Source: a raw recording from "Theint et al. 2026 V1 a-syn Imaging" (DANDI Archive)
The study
Lewy body dementias involve alpha-synuclein aggregates in cortical neurons and impaired visual perception. The authors inject primary visual cortex (V1) of Thy1-jRGECO1a mice with alpha-synuclein pre-formed fibrils, which seed aggregates, or a control solution, then image the awake mice through a cranial window over the following months.

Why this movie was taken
It is one of many recordings made to compare spontaneous and visually evoked activity. Mouse 973, awake and head-fixed, faces a black screen 4 months after injection; the file does not say which injection. Two-photon imaging of upper-layer V1, depth not stated. jRGECO1a brightens when neurons and their processes fire; it does not report aggregates. Left: fluorescence. Right: dF/F in the same field against each pixel's 30th percentile in this clip, 0% black to +60% white; faint flickering grain is photon noise. Pixels 1.1 µm. The clip is an excerpt (raw frames 553-1152 of 3000, at 10 Hz), four averaged per frame: 150 frames, 0.4 s apart, 0 to 59.6 s. Averaging blurs fast events; activity sustained through most of the clip enters the baseline. Frames are rigidly aligned, but motion in depth remains, and bleaching is not corrected. Not chosen for its content; it may be uneventful.

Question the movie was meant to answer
Which cells or processes, if any, change in brightness without a visual stimulus, when, where and how often?

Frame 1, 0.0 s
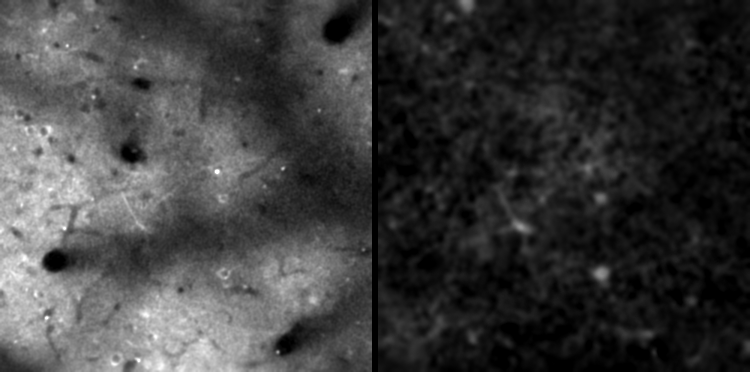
This is the upper cortex of V1 in an awake mouse, probably near the layer 1/2 border, because few cell bodies sit in a dense felt of dendrites and axons. That neuropil supplies most of the jRGECO1a glow. Scattered ring-shaped cells are neurons whose indicator fills the cytoplasm and largely spares the nucleus. Unlabelled blood leaves round dark holes where vessels dive into the cortex and thin dark lines along capillaries, while the broad dim bands are probably shadows of surface vessels. Compact bright puncta may be indicator trapped in lysosomes, known for jRGECO1a, and cannot be read as alpha-synuclein.

When a neuron fires, calcium enters through voltage-gated channels, binds the indicator and brightens it. With a black screen, activity must come from recurrent cortical input, thalamus and brain-state signals. The experiment asks whether seeded aggregates alter this ongoing activity, though this animal's injection is unknown.

At the start, most neuropil is close to its baseline, but a few elements are already raised: a slender process, likely a dendrite, with its signal strongest at one end, and two spots that match ring-shaped cell bodies. Their calcium is probably elevated by recent firing, although a single frame cannot show whether it is rising or decaying, or exclude slight movement in depth.

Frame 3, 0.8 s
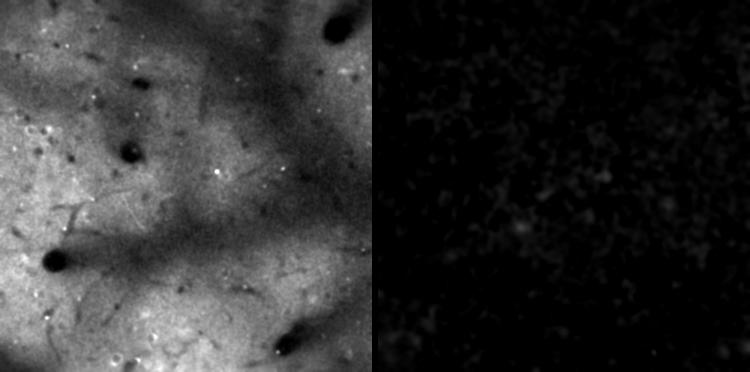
The two ring-shaped neurons and the neuropil fall back together, as expected when a brief shared episode of firing ends and calcium is cleared. The cells lose most of their signal within 0.4 s. jRGECO1a is fast enough for this: in Thy1 mice its half-decay after visual responses is about 0.11-0.18 s, measured under anaesthesia (PMC6181368). By 0.8 s both outlines have largely gone from the fluorescence itself, because indicator holding little calcium is dim and a quiet cell sinks into the surrounding neuropil. The lower cell's dark nucleus is still in place, and the bright punctum beside the upper one stays put. Calcium decay can therefore account for the change, although a small shift in depth cannot be excluded.

The slender process fades more gradually, its bright end lasting longest, which could reflect more calcium there or a few further spikes. The neuropil's drop is widespread, consistent with shared network input subsiding. No neuron shows a convincing new transient.

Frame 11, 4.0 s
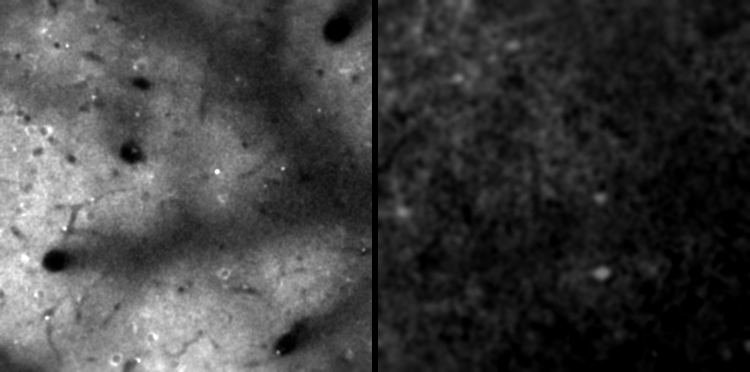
The upper of the two neurons raised at the start, just below the brightest punctum, fires again and gives the first complete calcium transient, probably from a short burst of spikes. Its body is faintly raised at 2.4 s, reaches at least +90% at 2.8 s and has nearly returned to baseline by 3.6 s. The neighbouring punctum stays steady, and the other ring, across the vessel shadow, stays quiet at the peak, so calcium entry explains this better than a depth shift. A body cut off by the upper edge of the field is already strongly raised at 2.4 s and also fades by 3.6 s. Short slender segments, probably dendrites, rise with the central cell, although their connection to it is not traceable.

Neuropil rises weakly around these events, subsides, then brightens broadly at 4.0 s, strongest in the upper left. This is probably a wave of shared cortical input: blood, which holds no indicator, is left as dark tracks in dF/F. The ring across the vessel shadow brightens again too; its dark nucleus never left view, so it probably fired rather than refocused. Slight movement may still contribute.

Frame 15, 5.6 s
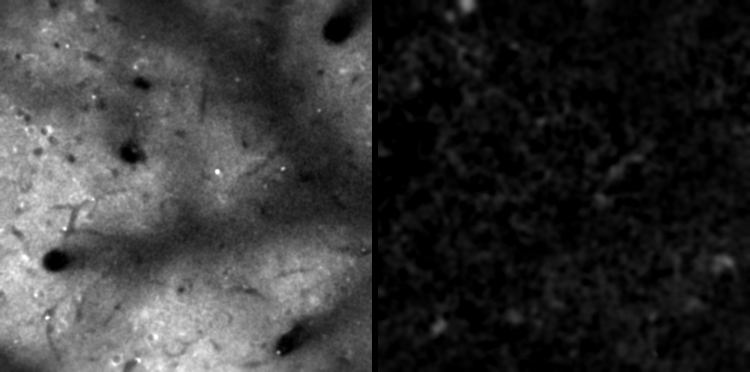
Several neurons and their processes light up around a broad rise in neuropil, which peaks at 4.4 s and then subsides, so shared input and individual firing probably overlap here. The neuron just below the brightest punctum is active again at 4.4-4.8 s, at about half its first height, and the ring across the vessel shadow peaks at 4.4 s. The body at the upper edge rises from 4.4 s, exceeds +60% at 4.8 s with fine processes around it, then fades over the next 0.8 s, a time course that fits a burst of spikes followed by calcium clearance.

The slender process just above the broad vessel shadow, probably a dendrite, was raised at 0.0 s and fills again at 4.8 s, brightest at its lower end, which supports repeated activation. A second process with a compact bright end, toward the lower left, builds from 4.4 s and is strongest around 5.2 s. The first disappears and the second almost does by 5.6 s. That is within reach of jRGECO1a decay (PMC6181368), and nearby capillaries keep their contrast, so both probably carried calcium transients.

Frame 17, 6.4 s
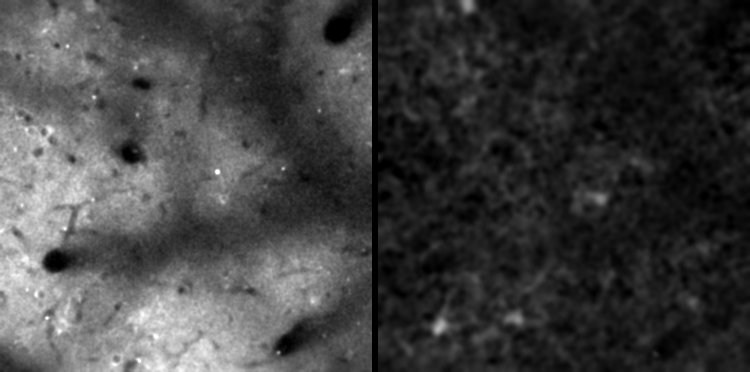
The neuron just below the brightest punctum fires again, little more than a second after it was last active at 4.4-4.8 s, so its spontaneous activity comes in repeated brief bursts. Its body is barely raised at 5.6 s and shows a compact peak at 6.0 s while nearby capillaries still look much as before, which favours calcium entry over movement. By 6.4 s the peak is weaker and a fainter partial outline appears beside it. This response is smaller than the one at 2.8 s, plausibly reflecting fewer spikes.

Toward the lower left, the process with a compact end is dim at 6.0 s, then returns at 6.4 s with its thin shaft visible. A body to its right, which also rose briefly at 2.8 s, strengthens steadily throughout. Neuropil rises with them, mainly on the left and at the lower right, so renewed network input could drive all three. The capillaries and puncta keep their contrast, so refocusing is a weaker explanation, though a slight movement in depth remains possible.

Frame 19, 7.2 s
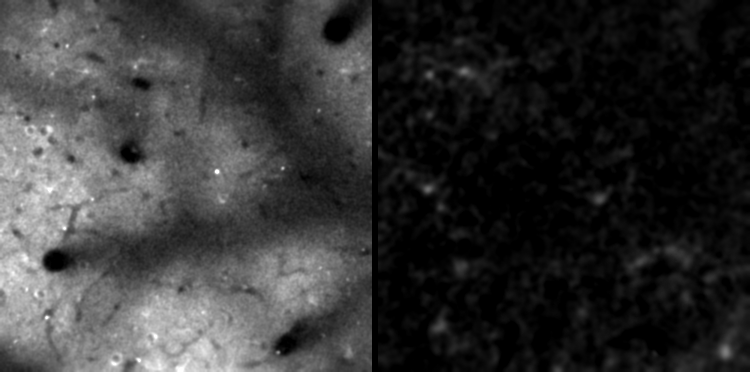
The network input raising the neuropil subsides: the diffuse signal weakens at 6.8 s and is low across most of the field by 7.2 s. The neuron just below the brightest punctum stays raised longer than its surroundings. Its compact signal holds through 6.8 s and is weaker but present at 7.2 s, while the partial outline beside it fades. Because jRGECO1a usually loses half its signal within a few tenths of a second, this slow decline probably means that the cell kept firing a few spikes.

The two structures toward the lower left behave differently. The one with a compact end dims stepwise, whereas its right-hand neighbour nearly vanishes within 0.4 s, as a single short transient would. Faint processes, probably dendrites, appear in the upper left and below the broad vessel shadow on the right at 6.8 s, and a spot is rising near the lower right corner at 7.2 s. These are still too faint to be secure as firing, but the landmarks around them do not change, so nothing points to refocusing.

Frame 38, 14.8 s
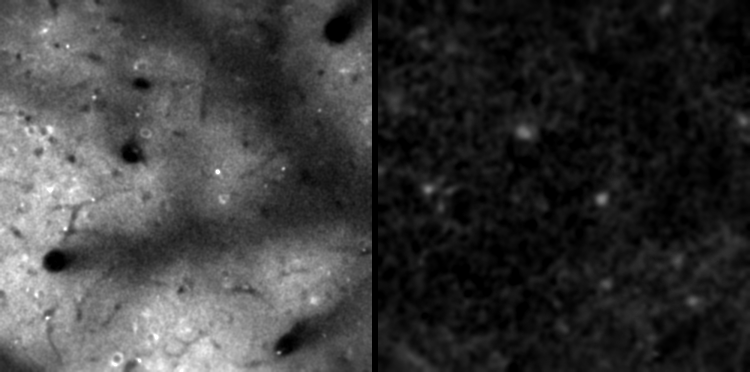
Individual neurons take turns firing, probably in brief bursts, while the neuropil stays mostly low, so spontaneous activity here is sparse and not locked across cells. The spot near the lower right corner proves to be a neuron that fires twice: it exceeds +60% at 7.6 s, is almost down by 8.8 s, and is bright again at 9.6-10.0 s. A small body below the broad vessel shadow responds at 8.0 s. The neuron below the brightest punctum is strongly raised at 8.4 s, quiet from 9.6 to 12.4 s, then raised from 13.6 to 14.8 s, which supports repeated activation. A ring-shaped cell near the left edge exceeds +60% at 9.6 s and has mostly recovered 0.4 s later while neighbouring rings change little, favouring firing.

At 13.6-14.0 s a long, straight process, probably a dendrite, lights up toward the middle left-hand penetrating vessel and has faded by 14.8 s. Back-propagating spikes or a local dendritic spike could admit this calcium. A ring just above that vessel brightens weakly at 14.8 s, probably through a small response of its own.

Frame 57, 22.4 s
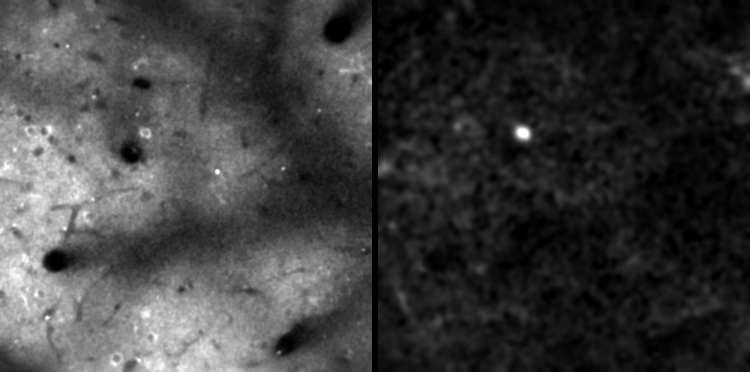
Two neurons in turn produce the strongest responses so far, probably bursts of spikes, after several quieter seconds. At 21.2 s a neuron beside the capillary branch near the lower left penetrating vessel exceeds +80% together with a thick process, probably a dendrite, then decays stepwise and is gone by 22.4 s. As it fades, the ring just above the middle left-hand vessel, only weakly raised at 14.8 s, jumps from a faint signal at 21.6 s to at least +130% at 22.0 s and is still near +100% at 22.4 s, with capillaries unchanged, so it fired.

Earlier, the straight process of 13.6 s fills again at 15.6 s, and the slender process above the vessel shadow follows at 16.0 s, with thin branches converging on its bright end. Right-hand neuropil falls first, by 16.0 s, and the left follows at 16.4 s; fixed landmarks also shift then, so movement may add to a loss of local input. At 18.0 s a star-shaped neuron with several dendrites, close above the capillary branch, fires. The neuron below the brightest punctum is last raised at 15.6 s.

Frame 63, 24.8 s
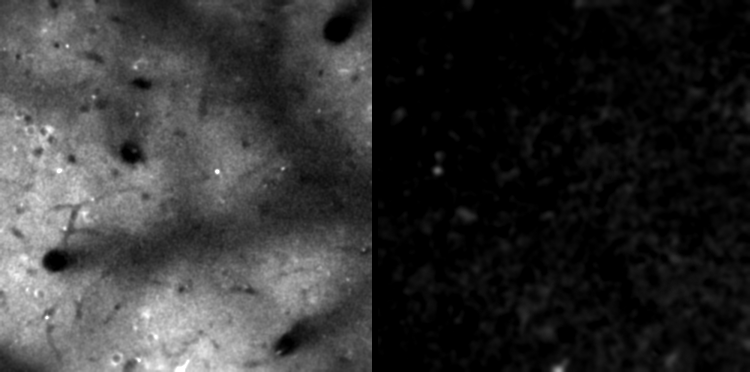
A neuron beside the capillary branch near the lower left penetrating vessel fires a brief burst; it is the same cell that responded at 21.2 s. Its body is faintly raised at 23.6 s, far exceeds +60% at 24.0 s together with a tapering process, probably a dendrite, then halves by 24.4 s and is almost at baseline by 24.8 s. The capillaries beside it barely change, so calcium entry is the better explanation than a depth shift. The decay is ordinary for jRGECO1a, and the faster loss of the dendrite's signal fits quicker calcium clearance from a thin process.

The ring just above the middle left-hand vessel, very bright at 22.4 s, decays over the next 0.8 s before this cell peaks, and neuropil stays low throughout, supporting sparse, staggered firing. At 24.8 s a body or process cut off by the lower edge lights up, and small puncta stand out on the left as the left-hand neuropil darkens; neither is yet secure as firing.

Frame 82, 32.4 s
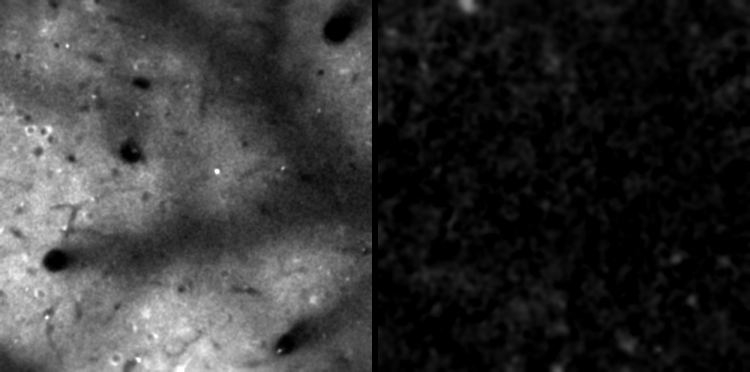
Several neurons fire in turn while surrounding neuropil stays low or rises only locally, extending the sparse, staggered pattern. A body cut off by the right edge is active at 26.0-28.0 s. A neuron near the lower edge, with a tapering, curved process that is probably a dendrite, is raised from 26.0 to 27.6 s, quiet at 28.8 s and raised again from 29.2 to 30.8 s, so it fired at least two bursts or trains. The curved capillary beside it stays in view throughout.

The neuron below the brightest punctum responds at 26.4 s, strongly at 28.0-28.4 s, where it exceeds +60%, and again at 31.2 s; in between it returns to baseline. The ring across the vessel shadow stays quiet at 28.0 s but is bright at 28.8-29.2 s, as lower-right neuropil and an elongated process beside the lower-right penetrating vessel also rise, which hints at shared local input. Cells 80 µm apart thus fire independently. The star-shaped neuron above the capillary branch is raised at 31.2 s.

By 32.4 s these cells are quiet; only the body at the upper edge is clearly raised.

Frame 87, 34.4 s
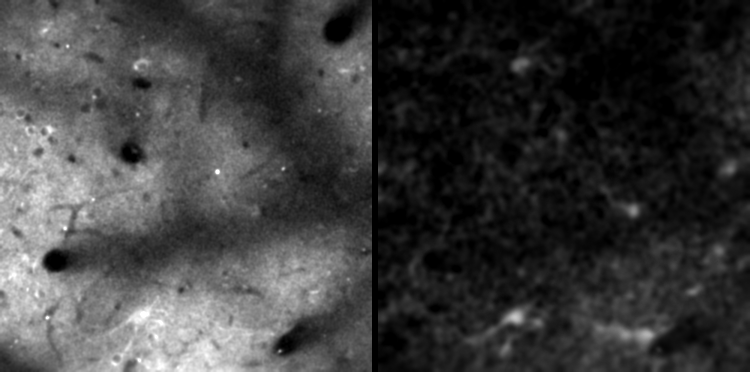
After roughly a second of quiet, several separate neurons light up within 0.8 s, and by 34.4 s lower-right neuropil rises with them, so this activity is more clustered than the earlier turn-taking, perhaps through shared local input. The upper-edge body is already dim at 32.8 s. At 33.6 s a ring just above the small upper vessel brightens, then partly fades; this is a different cell from the ring by the middle vessel that fired at 22.0 s. A compact body just above the right part of the broad vessel shadow appears with it and holds through 34.4 s as its slender process emerges. It lies over 100 µm from the slender process active at 4.8 s, so it is another element.

A neuron near the lower edge, which also rose at 2.8 and 6.4 s, builds more slowly from 33.6 s, and by 34.4 s its body and a long process, probably a dendrite, stand out. The elongated process beside the lower-right penetrating vessel, active at 29.2 s, follows from 34.0 s. Such ramps fit sustained spiking. Fixed landmarks shift slightly around 32.4 s, before the cluster, and hold through 34.4 s, so refocusing is unlikely to produce it.

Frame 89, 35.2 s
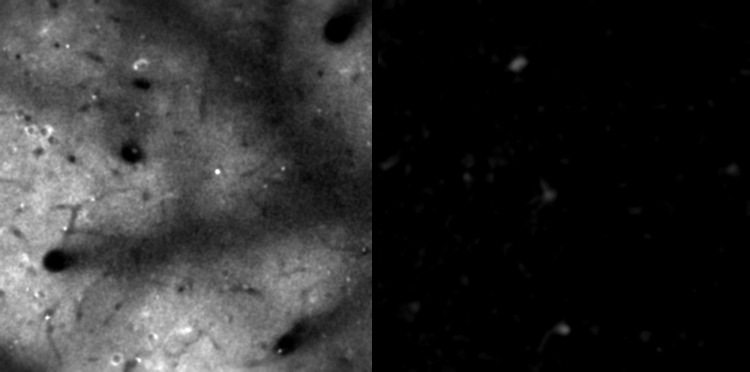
The shared input subsides and the neuropil falls to or below its own baseline almost everywhere by 35.2 s. A drop this complete within 0.4 s is possible for jRGECO1a, and capillaries and puncta do not change with it, so ended input plus calcium clearance is the simpler reading, with slight movement as a possible addition.

The cluster of active elements had already begun to break up at 34.8 s. The compact body above the broad vessel shadow and the neuron near the lower edge both fade steeply, the latter with its long process, as transients here usually do. The process beside the lower-right vessel weakens more gradually. The ring above the small upper vessel instead strengthens at 34.8 s and remains raised after the surrounding drop, so it probably fired a second time.

At 35.2 s a small body with branching processes appears left of centre, and the neuron with the curved process near the lower edge, active at 26-31 s, begins to rise again. They rise against the general fall, so probably contain fresh calcium.

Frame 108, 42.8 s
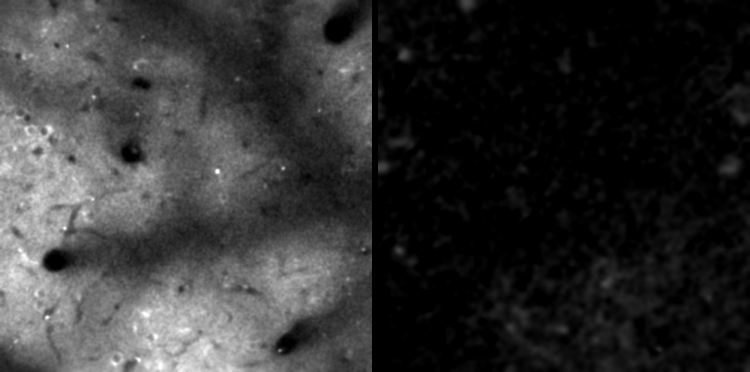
A neuron near the lower edge fires repeatedly while the surrounding neuropil stays mostly low. Its body and curved process, probably a dendrite, are bright at 35.6 s and still raised at 36.4 s, inconspicuous at 37.6 and 39.2 s, then bright again at 40.0-40.4 s. It is weaker from 41.6 s and gone by 42.8 s. The curved capillary beside it remains visible at the peaks and after the signal has gone, so calcium entry explains this better than refocusing.

Others fire between its bursts: the neuron below the brightest punctum nears +60% at 38.0 s and is largely down 0.4 s later, and a ring-shaped cell lower left of the curved process follows at 38.4-38.8 s. The upper-edge body is raised at 36.8-38.0 s and again from 40.0 to 42.4 s, strongest at 42.0 s, probably through repeated firing.

At 35.6 s, left-hand neuropil and several embedded spots rise while the right stays at its floor, and this recurs more weakly at 36.4 s. Regional input is plausible, though uneven tilt or movement could contribute. By 42.8 s, lower-right neuropil and two spots near the right edge rise weakly, too faintly to call firing.

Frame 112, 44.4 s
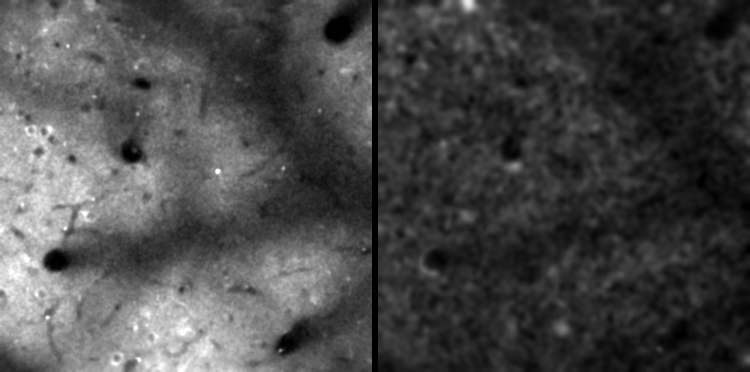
Neuropil activity builds into a field-wide wave, the largest so far. The diffuse signal is at its floor at 43.2 s, rises on the left at 43.6 s, covers most of the field by 44.0 s and more than doubles by 44.4 s. A ramp over about a second fits shared cortical input or a brain-state change engaging many axons and dendrites; in other recordings V1 neuropil fluctuates coherently over at least 200 µm (PMC5519560). Blood-filled vessels stay dark, as expected if indicator-filled tissue brightens. Bright crescents on the lower rims of two vessels show that the brain also moves slightly at 44.4 s.

The neuron near the lower edge fires again as this begins. Its body and curved process appear at 43.6 s, peak at 44.0 s and shrink to a faint spot by 44.4 s, an ordinary decay, while its nearby capillary stays in view. A body at the right edge is also raised at 43.6-44.0 s. The upper-edge body strengthens from 43.6 to 44.4 s, probably firing with the wave. A spindle-shaped body or process near the upper vessel brightens at 43.2 s, before the neuropil, then fades.

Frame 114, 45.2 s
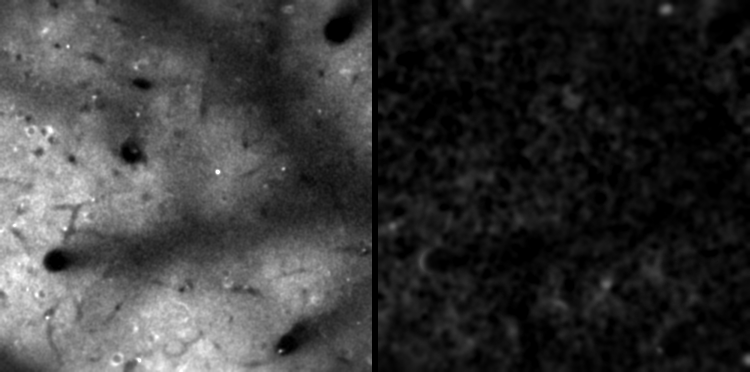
The field-wide neuropil wave decays almost as quickly as it built. The diffuse signal is clearly weaker at 44.8 s, most of all at the upper left, and by 45.2 s only about a third of it remains, mostly toward the lower centre and left. Subsiding shared input followed by calcium clearance explains such a fall. Movement is a poor explanation for the end of the wave: the bright crescents on the vessel rims change position, but the slight displacement that appeared with the wave persists at 45.2 s while the neuropil keeps falling. It could still have added to the wave's apparent size.

The upper-edge body drops from very bright to weak by 44.8 s, as expected for jRGECO1a once spiking stops. A spot near the upper right vessel appears at 44.8 s and holds at 45.2 s, matching a newly visible ring. Bodies cut off by the right and lower edges light up at 44.8 s. Another faint spot emerges below the broad vessel shadow at 45.2 s. These could be neurons firing, but with the plane still displaced refocusing remains possible.

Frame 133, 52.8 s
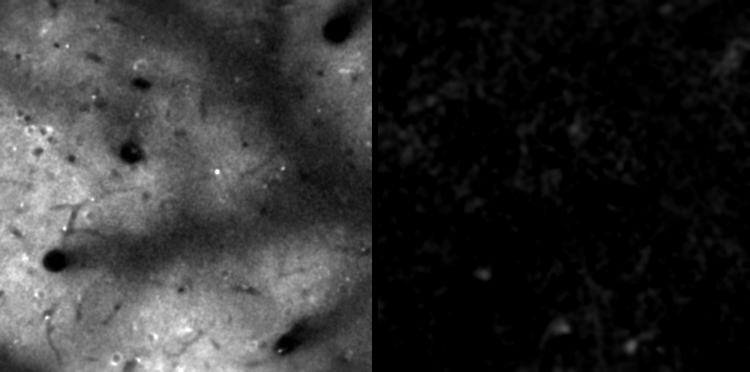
Separate neurons again fire in turn, most probably in brief bursts, while the neuropil returns to a low level after the wave. A cell near the right edge is bright at 46.4 s. At 46.8-47.2 s one of the left-hand rings exceeds +60%, and the neuron beside the capillary branch, active at 21.2 and 24.0 s, gives a smaller response; the ring is still raised at 48.8 s. At 47.2-47.6 s a neuron beside the lower-right penetrating vessel shows a tapering process, probably a dendrite, visible even in the fluorescence.

The star-shaped neuron just above the capillary branch, about 20 µm from the cell active at 24.0 s, fires from 50.8 s and peaks at 51.6 s with radiating processes, near baseline by 52.8 s. The capillary stays visible throughout, favouring calcium entry. It was also active at 18.0 and 31.2 s. The ring above the middle left-hand vessel exceeds +60% at 52.0 s, as it did at 22.0 s. At 52.4 s a neuron beside the lower-right vessel and another under the vessel shadow flare with their processes over very low left-hand neuropil, so quiet neuropil does not require silent cells. By 52.8 s both have largely decayed.

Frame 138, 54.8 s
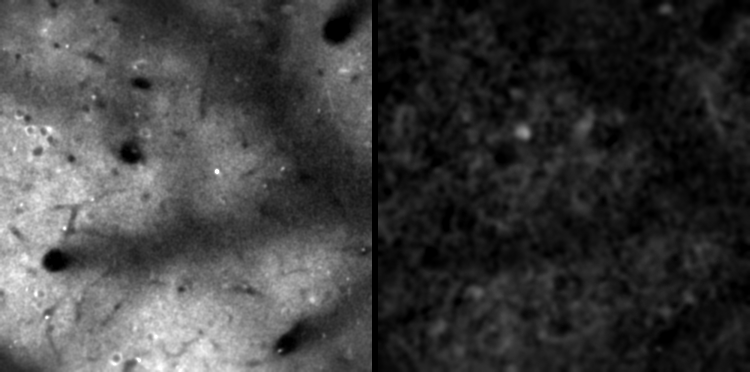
Separate neurons again take turns, then the neuropil as a whole begins to rise. The lower-edge bodies still faintly raised at 52.8 s are lost by 53.2 s; this is the tail of transients that peaked at 52.4 s and fits calcium clearance.

The ring-shaped cell at the left edge that was active at 9.6 s becomes very bright at 54.0 s, is about half as bright at 54.4 s and almost gone by 54.8 s. Its neighbouring rings barely change, which favours a short burst of spikes. Branching processes in the lower centre, probably dendrites, are raised at 54.0 and 54.4 s but lost by 54.8 s. A bright crescent on the rim of the lower-left vessel at 54.0 s betrays movement, and other landmarks are slightly displaced too, so refocusing may have helped reveal them.

The ring above the middle left-hand vessel, active at 22.0 and 52.0 s, brightens again at 54.4 s and stays raised. Its earlier large transients make renewed firing likely. The diffuse rise at 54.8 s begins after the displacement is greatest, so shared input is the likelier cause, with movement a possible contributor.

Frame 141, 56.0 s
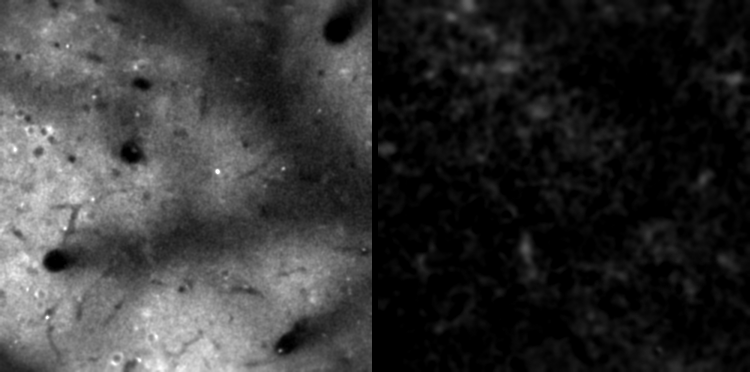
The rise in neuropil activity persists for about a second, then ends, probably as shared input subsides. Diffuse signal is strongest toward the upper left at 55.2 s, somewhat weaker at 55.6 s and low across most of the field by 56.0 s, with a little left in the upper left. Capillaries and puncta do not change between these moments, so movement is not needed to explain the fall. The ring above the middle left-hand vessel is strongest at 55.2 s, then halves by 55.6 s and sinks into the neuropil by 56.0 s, as a decaying transient would.

A second ring-shaped cell at the left edge, about 40 µm below the one active at 54.0 s, flares at 55.6 s and is faint by 56.0 s. It was also raised at 50.8 s. Its neighbours stay similar at the peak, favouring a brief burst of spikes. Toward the lower left, a process with a compact end fills from 55.2 to 55.6 s, then almost vanishes; it matches the one seen near 5 s, so it probably recurs. A spindle-shaped element newly visible in the vessel shadow at 56.0 s is too faint to interpret alone.

